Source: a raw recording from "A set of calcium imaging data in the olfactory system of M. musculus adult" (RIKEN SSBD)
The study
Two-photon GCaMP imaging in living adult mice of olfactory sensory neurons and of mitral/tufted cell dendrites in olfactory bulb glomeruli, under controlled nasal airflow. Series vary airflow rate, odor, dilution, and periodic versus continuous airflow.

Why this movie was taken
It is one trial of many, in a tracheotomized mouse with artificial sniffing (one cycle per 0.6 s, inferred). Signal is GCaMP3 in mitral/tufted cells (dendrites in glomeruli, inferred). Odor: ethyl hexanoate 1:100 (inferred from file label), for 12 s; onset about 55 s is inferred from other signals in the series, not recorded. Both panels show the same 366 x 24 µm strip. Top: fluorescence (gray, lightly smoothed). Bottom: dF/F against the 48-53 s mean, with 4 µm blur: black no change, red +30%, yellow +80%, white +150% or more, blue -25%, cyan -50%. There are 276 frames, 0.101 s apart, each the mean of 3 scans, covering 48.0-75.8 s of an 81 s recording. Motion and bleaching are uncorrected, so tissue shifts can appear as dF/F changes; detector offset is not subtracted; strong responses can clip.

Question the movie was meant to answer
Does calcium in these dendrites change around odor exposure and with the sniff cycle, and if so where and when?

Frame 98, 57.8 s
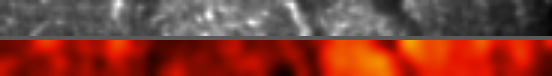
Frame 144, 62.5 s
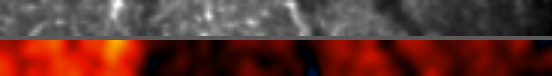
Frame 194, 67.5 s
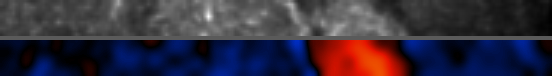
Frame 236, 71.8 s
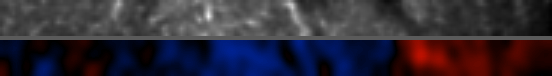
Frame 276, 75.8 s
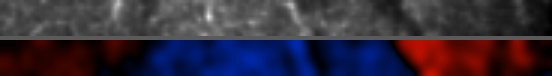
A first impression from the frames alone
One glomerulus rises as the odor response ends elsewhere and outlasts it by about 2 s. Seen: after the first responder's last burst at 66.5 s its calcium drains to the mean by 67.1 s, and the territory past the dark gap drops below its mean. Over the same interval the late glomerulus climbs from about 24% to 36%, peaks again near 36% at 67.8 s, is still strongly raised at 68.6 s and crosses its mean at 69.4 s. Its borders stay sharp. Slow odor clearance alone explains a tail more easily than a rise. Inference: release from lateral inhibition when neighbours fall silent, or a receptor that responds better as concentration falls. The rise is no larger than its earlier excursions of about 34%, so chance timing is possible.

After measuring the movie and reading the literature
One glomerulus surges as the odor stops
When a 12-second odor ended and three neighbouring areas fell or stayed flat, one already active relay station in a mouse's olfactory bulb brightened again and stayed active about two seconds longer; this was seen once, in one trial, and its cause is untested.

The deciding test, repeated trials with varied odor duration, could not be run: there is one offset in one trial. A check of the favoured mechanism that could be run came out against it. What follows is one glomerulus, once.

A mouse under artificial sniffing receives ethyl hexanoate while calcium is imaged in mitral/tufted dendrites (identity inferred in the record). Of four territories, the left bursts with every sniff, the central follows the sniff even without odor, the right responds hugely and adapts, and a narrow one between the last two starts latest and stays raised with little sniff rhythm.

The left territory bursts last at 66.5 s and is at its mean by 67.1 s, when the right one is below its mean. The narrow glomerulus climbs from 17-20% to 39% at 67.8 s, is 26% up at 68.6 s, and crosses its mean at 69.3-69.4 s. The gray panel agrees. Motion, focus, saturation, repeated frames and frame averaging do not explain it, and the central glomerulus shows that sniffing continued.

Is it more than wandering? Its two- and three-cycle rises exceed all 13 and all 12 such rises late in the odor, and it overshoots a forecast from the preceding 5 s by 17 points against at most 10 earlier. But the one-cycle rise only just leads (9.4 against 8.2 points, 14 comparisons), the 0.6 s rise is ordinary, and the climb begins at a dip at 65.5 s. Measured from there, over half comes by 67.0 s, before the first missed burst is complete. The peak is below the 51% reached early in the odor.

The cause is untested. Release from inhibition fits the step as neighbours fall silent, and fits the early climb while the right territory adapts. Yet across 15 odor cycles the glomerulus does not move opposite to its neighbours; the correlations are weakly positive. A fall in concentration through a preferred range is nearly as likely, since many such glomeruli respond less at high dose, and chance is about as likely as that. Imaging its sensory axons would help separate these.

The record does not mention the event and no source paper could be read. The nearest paper opened reports offset responses in mitral/tufted glomeruli and suggests release from inhibition, with odor and after-odor patterns anticorrelated. Left as new is only a single glomerulus, excited by the odor, that rises again around its end: a real event in this trial, and a new case of a known kind.

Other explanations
1. Falling concentration passing through a preferred range. Seen for it: rise then fall during washout. Literature: PMC11908152 reports nearly half of M/T glomeruli increasing then decreasing with concentration; its model needs interglomerular inhibition, so this overlaps with the best explanation. Against: L and R end within about one sniff, so residual odor must act only on a more sensitive receptor; yet this glomerulus responds last at onset (10% at 55.27 s, against 54.87 s for L, 54.97 for R, 55.07 for P). Untested: dilution series. About 25%.

2. Chance slow fluctuation. For: one event; dip at 65.5 s and climb before offset; bump to about 27% at 63.9 s cycle means; thin one-cycle margin (9.4 against 8.2). Against: 0 of 13 two-cycle and 0 of 12 three-cycle rises in the odor match it; forecast miss 17 against at most 10. Untested: repeats. About 25%.

3. Slow clearance, slow network decay or GCaMP3 kinetics alone. Against: these predict a fall, not a rise; L decays in about 0.6 s with the same indicator. They may explain tail length. About 10%.

4. Motion, focus, display or projection. Against: checks. Under 5%.

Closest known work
Nearest: PMC13066794 (opened), M/T dendritic glomeruli in awake mice. Same: offset evokes OFF responses lasting seconds, tentatively attributed to release from inhibition. Differs: ON and OFF patterns are anticorrelated across the population. What is left as new is narrow: one glomerulus excited by the odor that rises further around offset, with artificial sniffing. I did not see that described in the passages read.

PMC11908152 (opened): non-monotonic M/T glomeruli. Same compartment. Differs: passages read treat responses during the odor.

PMC3578271 (opened): juxtaglomerular cells whose OFF responses track offset across three odor durations, and rebound firing in 4 of 7 inhibited cells. Differs: single interneurons.

PMC3610170 (opened): apparent offset responses in awake mice can come from sniff bursts. Differs: here P's rhythm stays steady.

PMC5890244 (opened): varied M/T responses within a glomerulus; restricted to the first sniff.

PMC4585128 and PMC7335155 (abstracts only): habituation, and sensory-neuron antagonism; no offset rise mentioned there.

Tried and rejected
Drift: no step at 65-69 s. Focus: texture of the territory unchanged through 68.6 s. Saturation and repeated frames: none. Colour map: gray panel agrees. Spill from neighbours: they fall while it rises. Sniffing change: P's rhythm continues at 1.68 Hz.

Projection, averaging or excerpting: the strip is a single scanned plane per the record, each frame a mean of 3 scans (0.1 s) with 4 µm blur; neither can create a 1-2 s rise confined to one territory. A fixed 48-53 s baseline scales the trace but cannot change its time course. The excerpt ends at 75.8 s and the strip is 24 µm high, so the glomerulus is seen only in part and inhibitory sources outside are unseen.

Came out against the proposed mechanism: cycle-mean and slow correlations with neighbours are not negative. Fast opposition is weak and not relied on.

